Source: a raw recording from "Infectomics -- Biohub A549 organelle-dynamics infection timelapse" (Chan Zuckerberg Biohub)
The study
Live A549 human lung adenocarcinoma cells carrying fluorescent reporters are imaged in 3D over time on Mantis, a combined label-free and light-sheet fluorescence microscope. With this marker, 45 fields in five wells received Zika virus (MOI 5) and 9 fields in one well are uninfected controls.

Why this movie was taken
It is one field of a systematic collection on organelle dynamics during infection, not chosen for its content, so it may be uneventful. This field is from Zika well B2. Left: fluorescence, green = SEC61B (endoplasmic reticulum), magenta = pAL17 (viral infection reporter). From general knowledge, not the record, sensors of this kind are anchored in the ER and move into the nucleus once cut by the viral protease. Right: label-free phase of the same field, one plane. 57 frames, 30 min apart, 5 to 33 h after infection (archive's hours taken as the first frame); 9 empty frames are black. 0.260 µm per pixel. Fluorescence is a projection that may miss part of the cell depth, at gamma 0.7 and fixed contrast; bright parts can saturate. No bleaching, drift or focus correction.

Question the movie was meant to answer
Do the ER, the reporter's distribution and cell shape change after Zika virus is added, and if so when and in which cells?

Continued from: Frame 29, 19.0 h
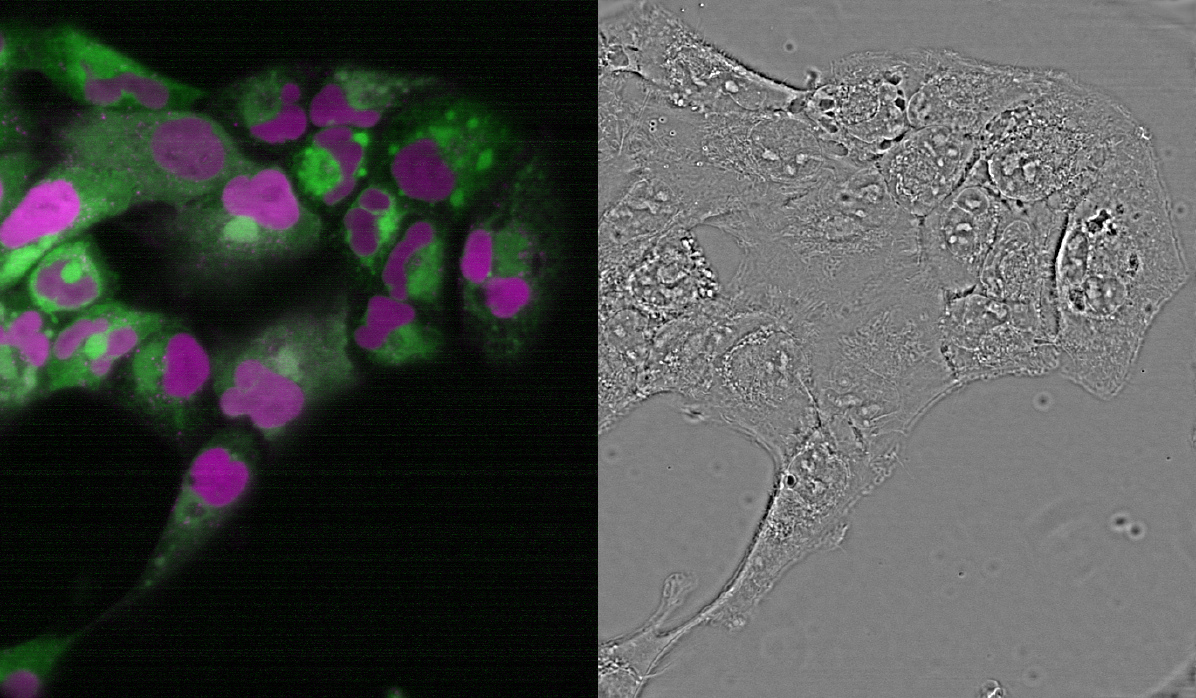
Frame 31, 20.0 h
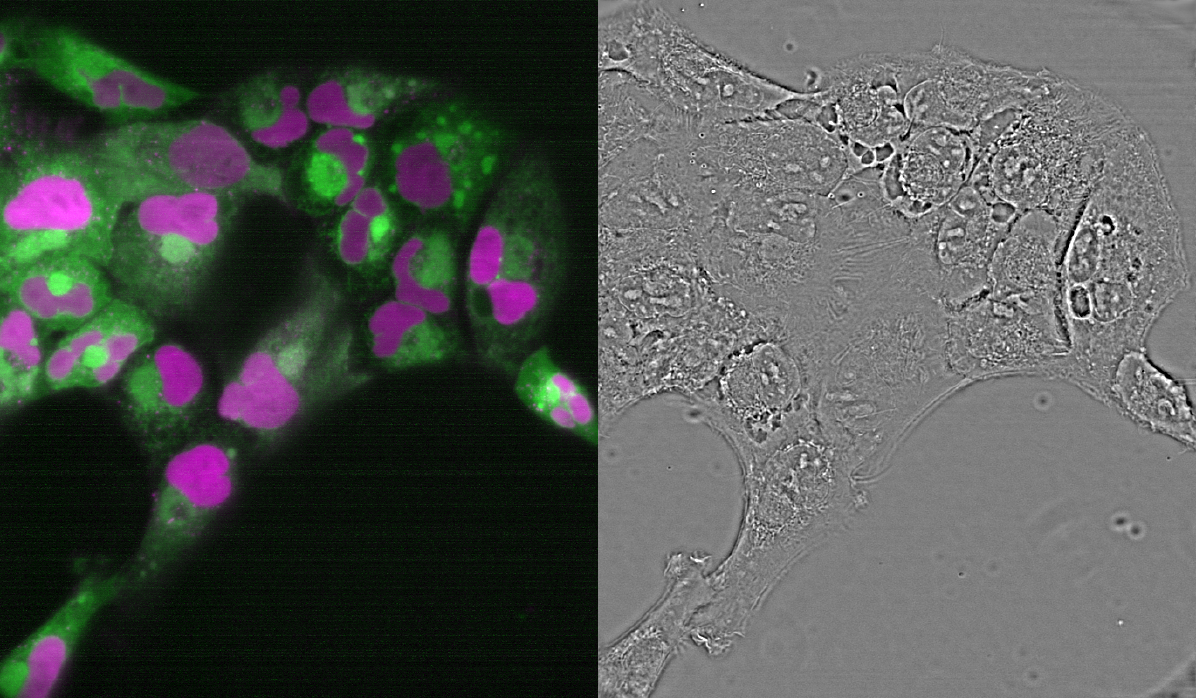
The infected-looking cells remain motile, and a newcomer extends the link between protease activity, ER gathering and nuclear deformation to a cell not followed before. It crawls in from beyond the tip by 19.5 h and contacts the tip cell by 20.0 h. SEC61B forms a bright mass between lobes of its pAL17-filled nucleus. With no record of its past, mitosis or ordinary ER clustering cannot be excluded as the cause.

The island's compact ER masses persist and slightly reshape their nuclei: one central nucleus now bends into a clear kidney shape around its dense spot. Stable masses with little new pAL17 gain suggest that most cells here are past the initial reporter switch.

The lone cell, which was crawling away at 16.5 h, now advances back along its tether, its ER-rich process thickening. The tip cell's dark bodies enlarge into rounded, clear-centred compartments, more like vacuoles than lipid droplets. Similar spaces open among the upper-edge cells, perhaps vacuoles or loosening contacts, but no cell visibly dies.

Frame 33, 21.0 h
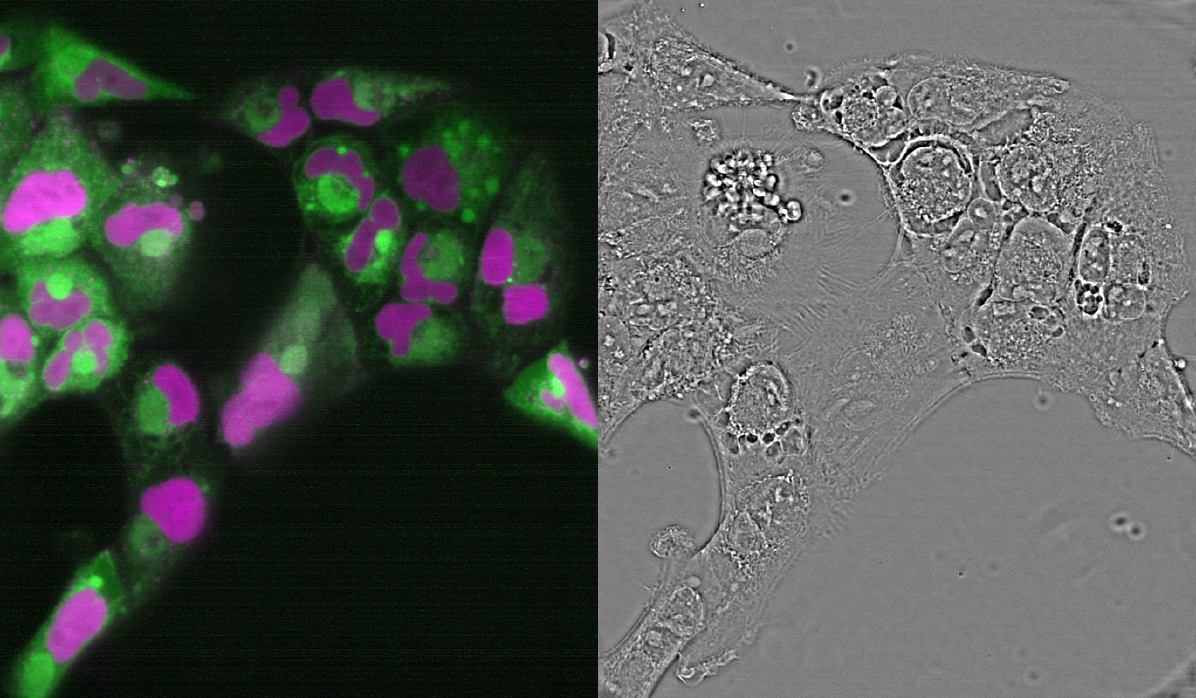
The first cell death now appears. The upper of the two upper central cells, whose pAL17 stayed modest while its neighbour's nucleus compacted, keeps a smooth nucleus through 20.5 h while its margin pulls back, leaving a thin pAL17-bearing retraction fibre. By 21.0 h its nucleus and spread ER are gone, replaced by a cluster of refractile blebs with a few SEC61B- and pAL17-bearing fragments. Breakup within 30 minutes suggests apoptosis. Much of the fluorescence is missing, through leakage or because the blebs lie above the imaged depth. Its loss breaks the cell bridge across the island and widens the gap.

Zika may have triggered this death, but this cell had only modest nuclear pAL17 and no compact ER mass. Neighbours with both survive, so neither marks imminent death here.

ER gathering continues: the lower inner cell's diffuse patch tightens into a round spot beside its lengthening nucleus. The lone cell rejoins the lower-edge cell, and the newcomer spreads against the tip cell.

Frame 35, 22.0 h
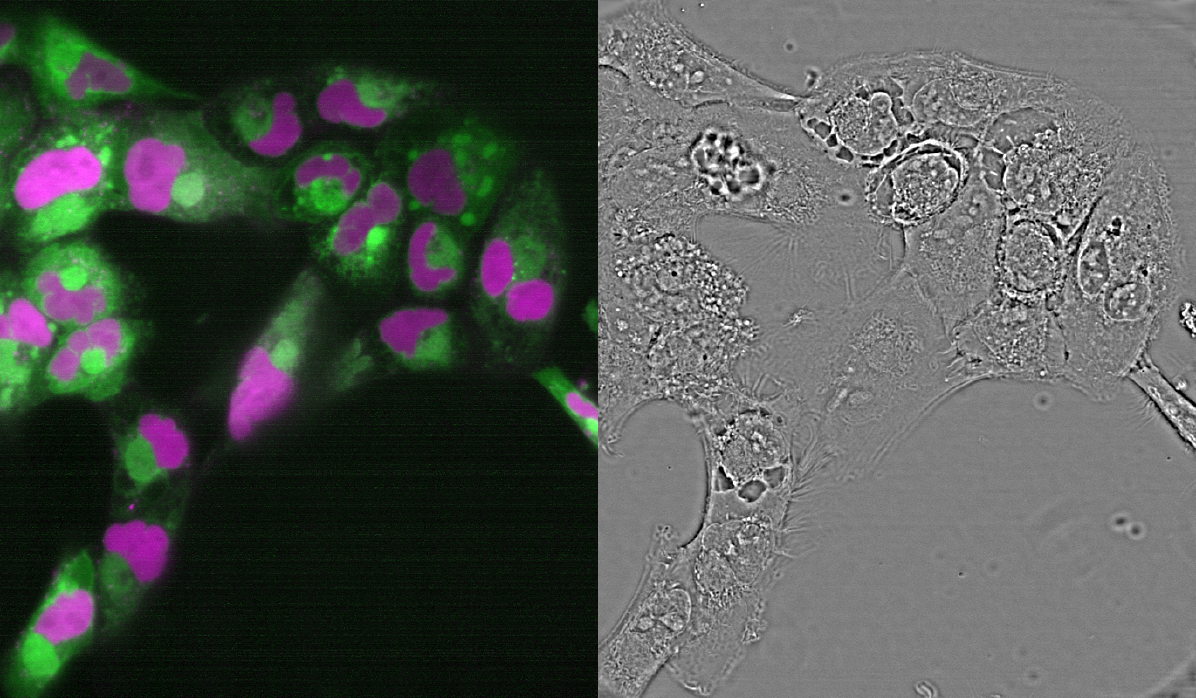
The island is repairing the break left by the dead cell. The surviving neighbour with the round SEC61B spot spreads across the gap and by 22.0 h reaches the upper-edge cells, restoring the bridge. Its pAL17-filled nucleus swings from lying along the gap to upright, with the ER spot ahead of it, so strong reporter release and compact ER still permit polarized migration. The dead cell's SEC61B and pAL17 fragments have faded or lifted away by 21.5 h, and its many small blebs give way to fewer, larger ones, consistent with late apoptotic swelling.

The elongated central cell's ER narrows while its thin lamella stays spread, leaving a distant SEC61B patch, perhaps joined by undetected tubules or belonging to a neighbour. The newcomer retracts into a narrow strand.

The tip cell's clear compartments mostly disappear, so they are reversible or moved out of focus. Beside the lower-edge cell, small round ones give way to larger angular spaces, probably fused vacuoles or widened intercellular gaps.

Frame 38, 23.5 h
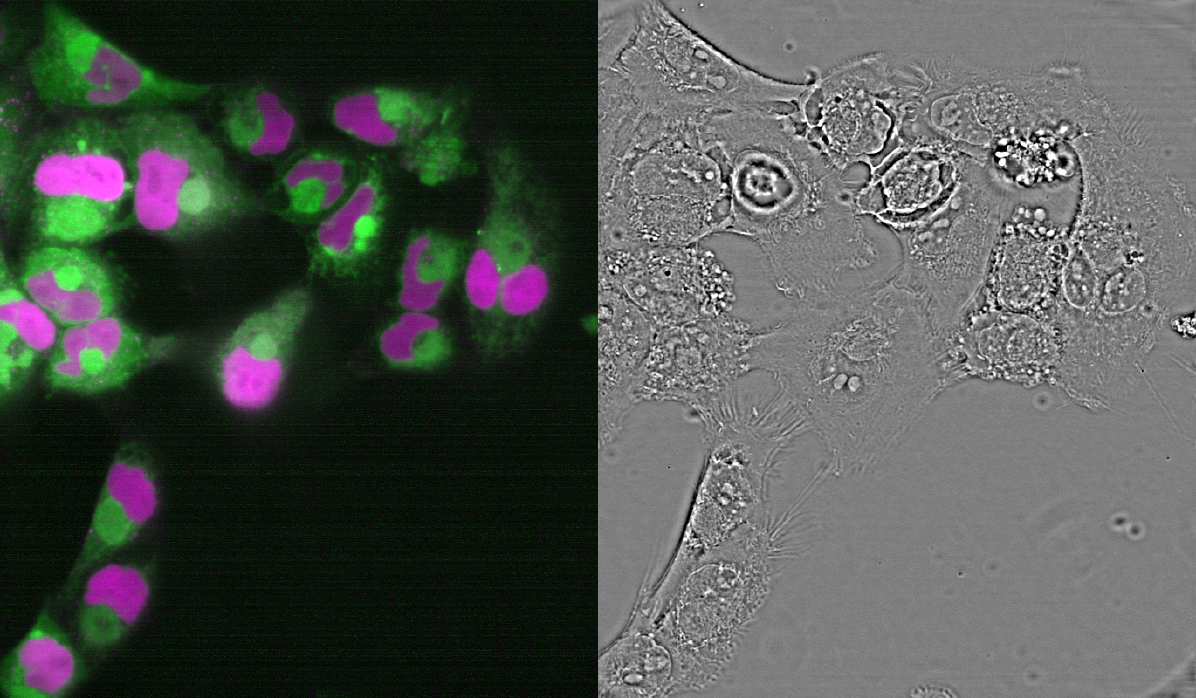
A second cell dies: the SEC61B-bright cell near the tip, whose ER had broken up into scattered globules by 18.5 h. It is still spread with an intact pAL17-positive nucleus at 22.5 h. By 23.0 h it has burst into refractile blebs holding SEC61B and pAL17 fragments, and by 23.5 h these shrink into a dense cluster that keeps SEC61B but has lost visible pAL17. This again suggests apoptosis, with the soluble reporter leaking out while membrane-anchored SEC61B stays. Both dead cells had modest nuclear pAL17 and no single compact ER mass. In other work, clustering of replication vesicles on one side of the nucleus delays death pathways in A549 cells (PMC13288479), so compact gathering may be safer than dispersal, but two deaths cannot establish that.

The island is loosening. The newcomer pulls away from the tip cell, and the lower-edge cell narrows and withdraws, leaving retraction fibres as its angular spaces vanish. The central cell's nucleus shortens and rounds, probably as tension from that lost tether falls. The first corpse has condensed into one swollen body.

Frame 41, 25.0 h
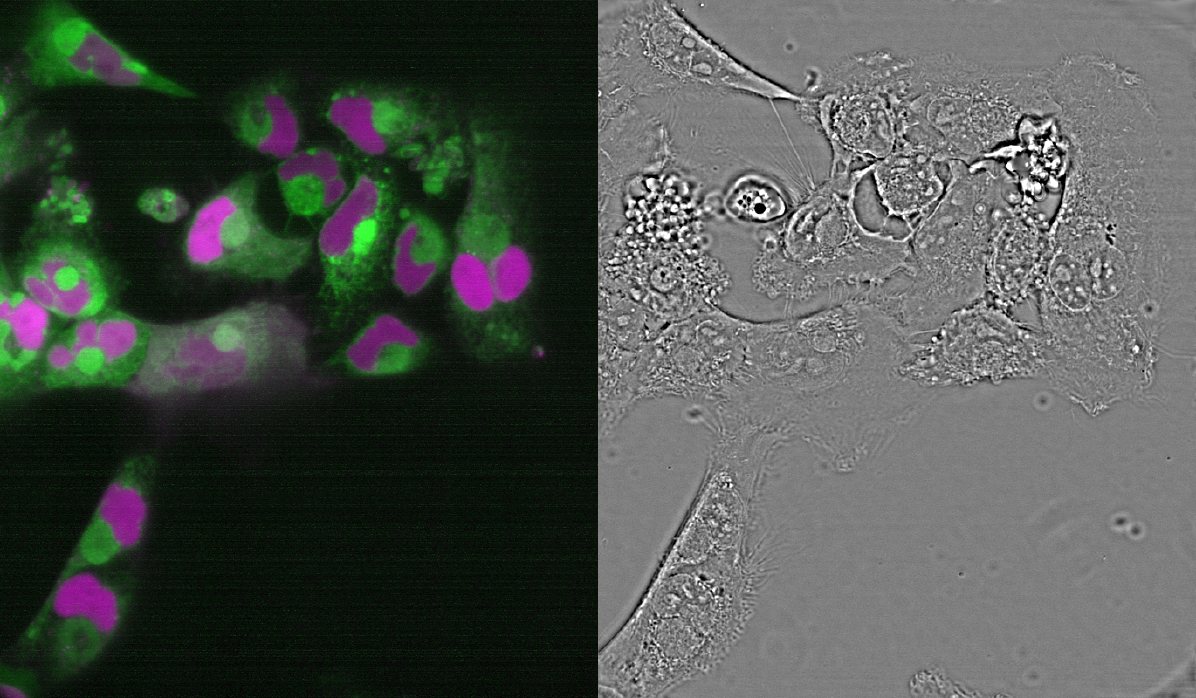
A third cell dies, and this one had both strong nuclear pAL17 and a large compact SEC61B mass, which weakens my 23.5 h suggestion that compact ER gathering is safer than dispersal. Beside the first corpse, it is still spread and intact at 24.5 h. By 25.0 h it is a cluster of refractile blebs with small SEC61B and pAL17 remnants, so the collapse, probably apoptosis, again takes under 30 minutes.

In the same half hour, a still-spread cell at the island's lower inner side loses most of its nuclear pAL17 into the cytoplasm, while its round ER spot persists. Its nucleus was deeply notched at 24.0 to 24.5 h, so its envelope has probably ruptured or become leaky. Early death or mitotic entry is possible, but it has not rounded.

The bridging cell contracts away from the new corpse, its nucleus becoming smaller and brighter, probably through compaction, and a gap reopens. Most other ER masses and lobed nuclei persist.

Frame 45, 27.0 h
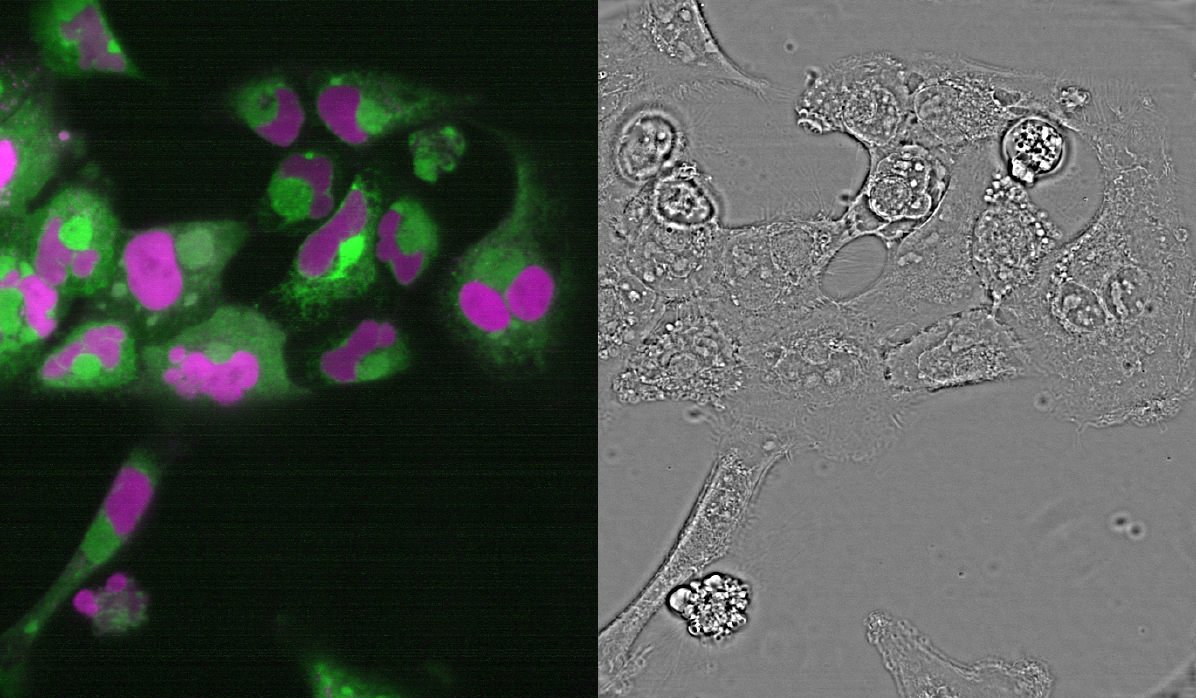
The lower inner cell survives, and its reporter returns to the nucleus. pAL17, spread through the cytoplasm at 25.0 h, refills the nucleus by 25.5 h without rounding or division, so I now favour transient envelope rupture with repair and re-import over early death or mitosis. The repaired nucleus is knobbly and by 27.0 h carries a cluster of small lobes beside the persistent ER spot, probably herniations where the lamina is weak.

A fourth cell dies, the outer of the two strung out beyond the island's edge. Still spread with a pAL17-filled nucleus at 25.5 h, it rounds by 26.0 h and blebs by 26.5 h. Some blebs hold pAL17 with little SEC61B, suggesting that sealed membrane traps the freed reporter. Its partner stretches into a spindle.

The bridging cell's nucleus swells into an oval, so the compaction at 25.0 h was reversible. The cell spreads toward its inner neighbours, shrinking the gap to a small hole, while the corpses round into swollen bodies.

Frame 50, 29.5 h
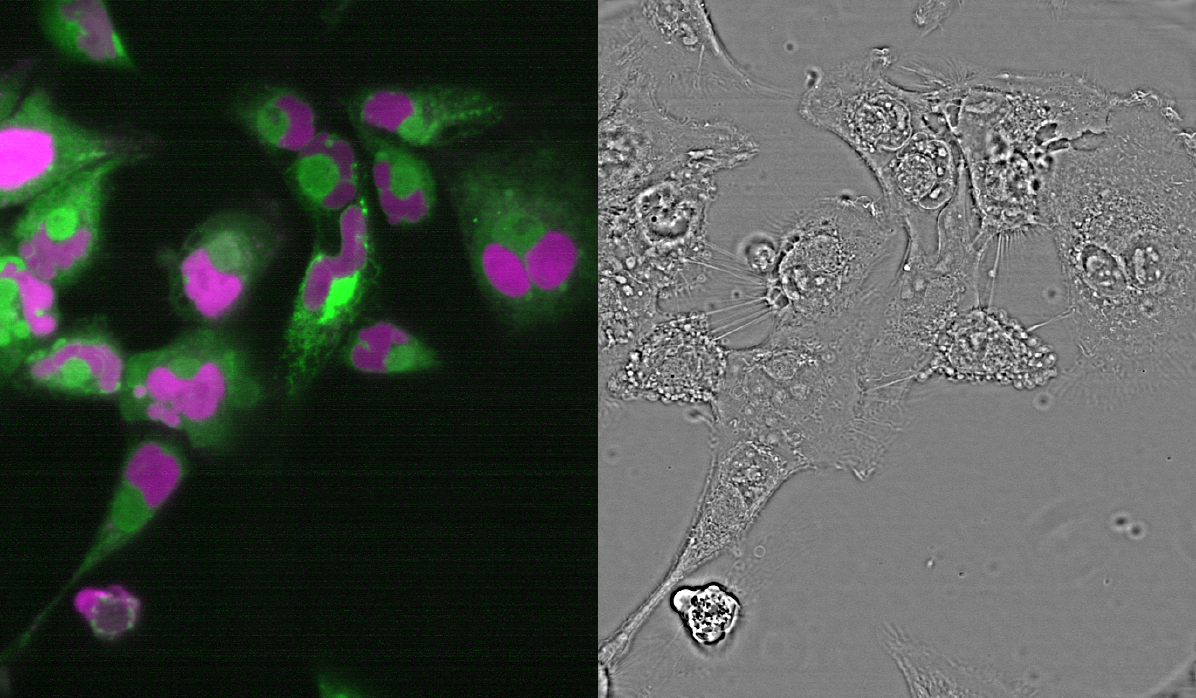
The surviving infected-looking cells are losing cohesion rather than dying: no new cell death appears. The bridging cell breaks its span by 27.5 h, reopening the hole, then pushes a lamella into the gap. By 29.5 h it has torn free of its inner neighbours, leaving taut retraction fibres. Its pAL17-filled nucleus becomes smaller and lobed behind the ER mass, probably through lost tension and ER pressure. The cell at the lower margin also draws in, trailing fibres, so weakening adhesion or stronger contractility is likely.

The elongated SEC61B-bright cell's nucleus bends into a constricted double bend by 29.5 h, its reporter retained, so this is deformation without obvious rupture. The lower inner cell's small lobes persist, and one now looks separate, perhaps a micronucleus.

The corpse beside the upper-edge cells loses its remaining SEC61B by 28.5 h as its refractile body crumbles into granules over a neighbour, through lysis or engulfment. The outer corpse's sealed blebs still retain pAL17. Its former partner re-contacts the island.

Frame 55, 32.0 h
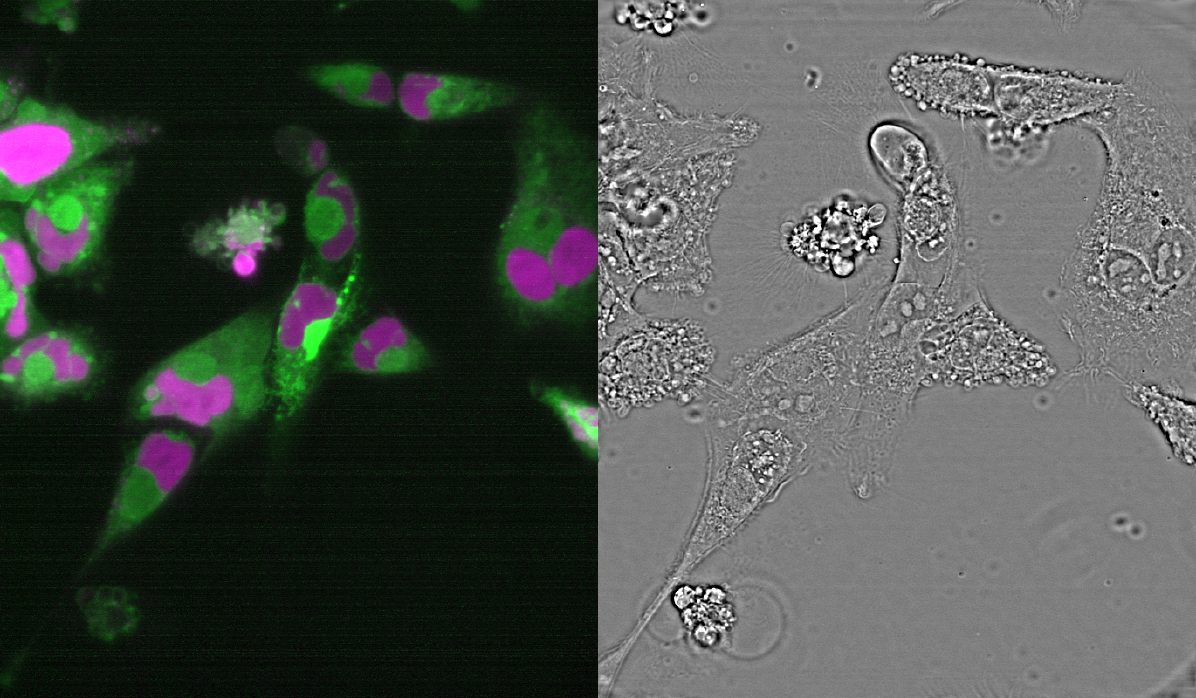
Cell death resumes, and this time the bridging cell shows a prelude. After tearing free it crawls up against the central pair, and from 30.0 h clear spaces open in its SEC61B network and its cytoplasm, probably vacuoles from swollen ER or endosomes. By 31.5 h it has contracted and its nucleus has shrunk; by 32.0 h it has blebbed, with pAL17 concentrated in one bead. Slow vacuolation followed by abrupt collapse could be apoptosis after ER stress or the paraptosis-like death with ER-derived vacuoles reported for Zika (PMC9555206). The frames report neither caspases nor ER stress, and the tip cell's similar spaces disappeared.

A spread cell at the field's upper margin also blebs by 32.0 h. The upper cell of the central pair becomes a smooth, refractile balloon with faint SEC61B and a shrunken nucleus, perhaps early lytic death.

The outer corpse loses its pAL17 by 31.0 h as a thin membrane balloon appears: its sealed blebs probably burst in secondary necrosis.

One upper-edge cell and the cell beneath it contract into a narrow pair and detach, leaving behind the other upper-edge cell, its sister from the 11.0 h mitosis, as the upper member of the central pair. The SEC61B-bright cell's double-bent nucleus rounds up, reporter retained, so that deformation was reversible. The lower inner cell spreads into the gap.

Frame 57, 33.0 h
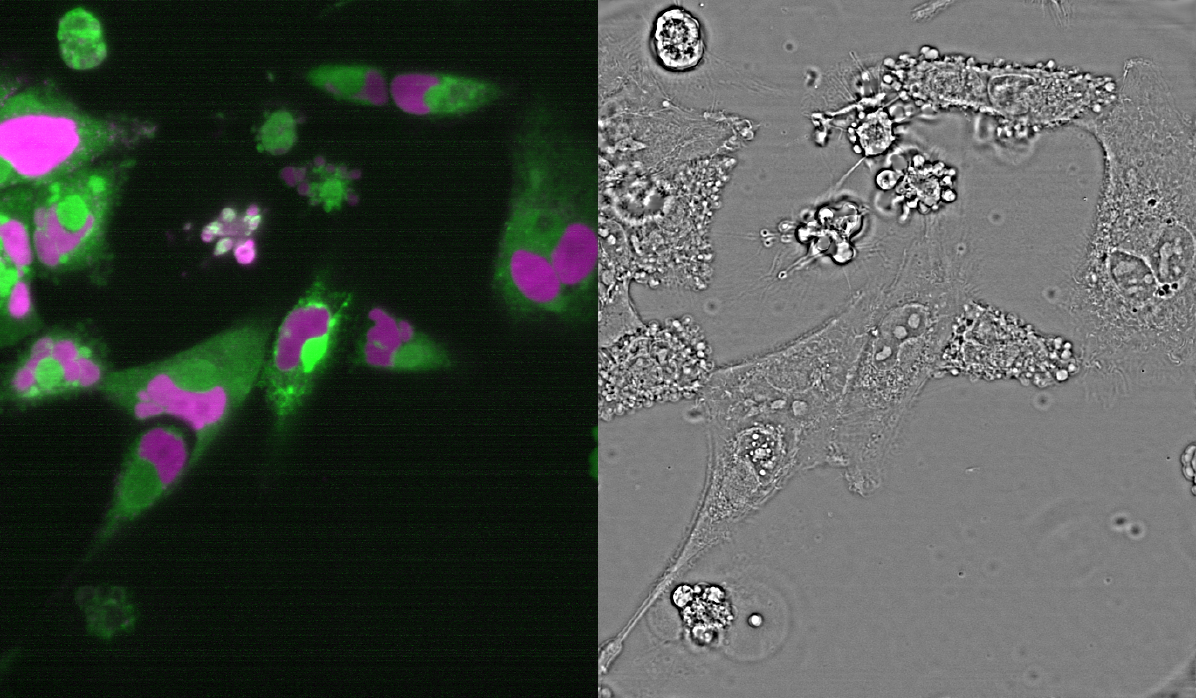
Death now takes both cells of the central pair in succession, and the second shows the whole sequence. At 32.0 h its nucleus still curls around a compact SEC61B mass. By 32.5 h the cell has drawn into a smooth, refractile oval with its nucleus intact, and by 33.0 h it is blebbed, with an SEC61B-rich core and pAL17 in peripheral blebs, as if soluble reporter escaped the nucleus while ER membrane stayed behind. Its upper partner blebs by 32.5 h, so the smooth balloon I called early lytic death at 32.0 h was more likely pre-apoptotic rounding. Death of touching neighbours could reflect similar infection timing or lost attachment; yet the sister of each, from the 11 h and 13 h divisions, is still spread or elongated and unblebbed in its nucleus, so shared ancestry does not set the time.

The bridging cell's corpse condenses into fewer blebs holding both markers, and the upper-margin corpse rounds into a single body.

The SEC61B-bright cell and lower inner cell remain spread with pAL17-filled, deformed nuclei, so reporter release and compact ER precede death here without fixing its timing. Uninfected fields in the same experiment grow toward confluence with no such run of deaths, which makes Zika the likely cause, though not a proven one for each cell.

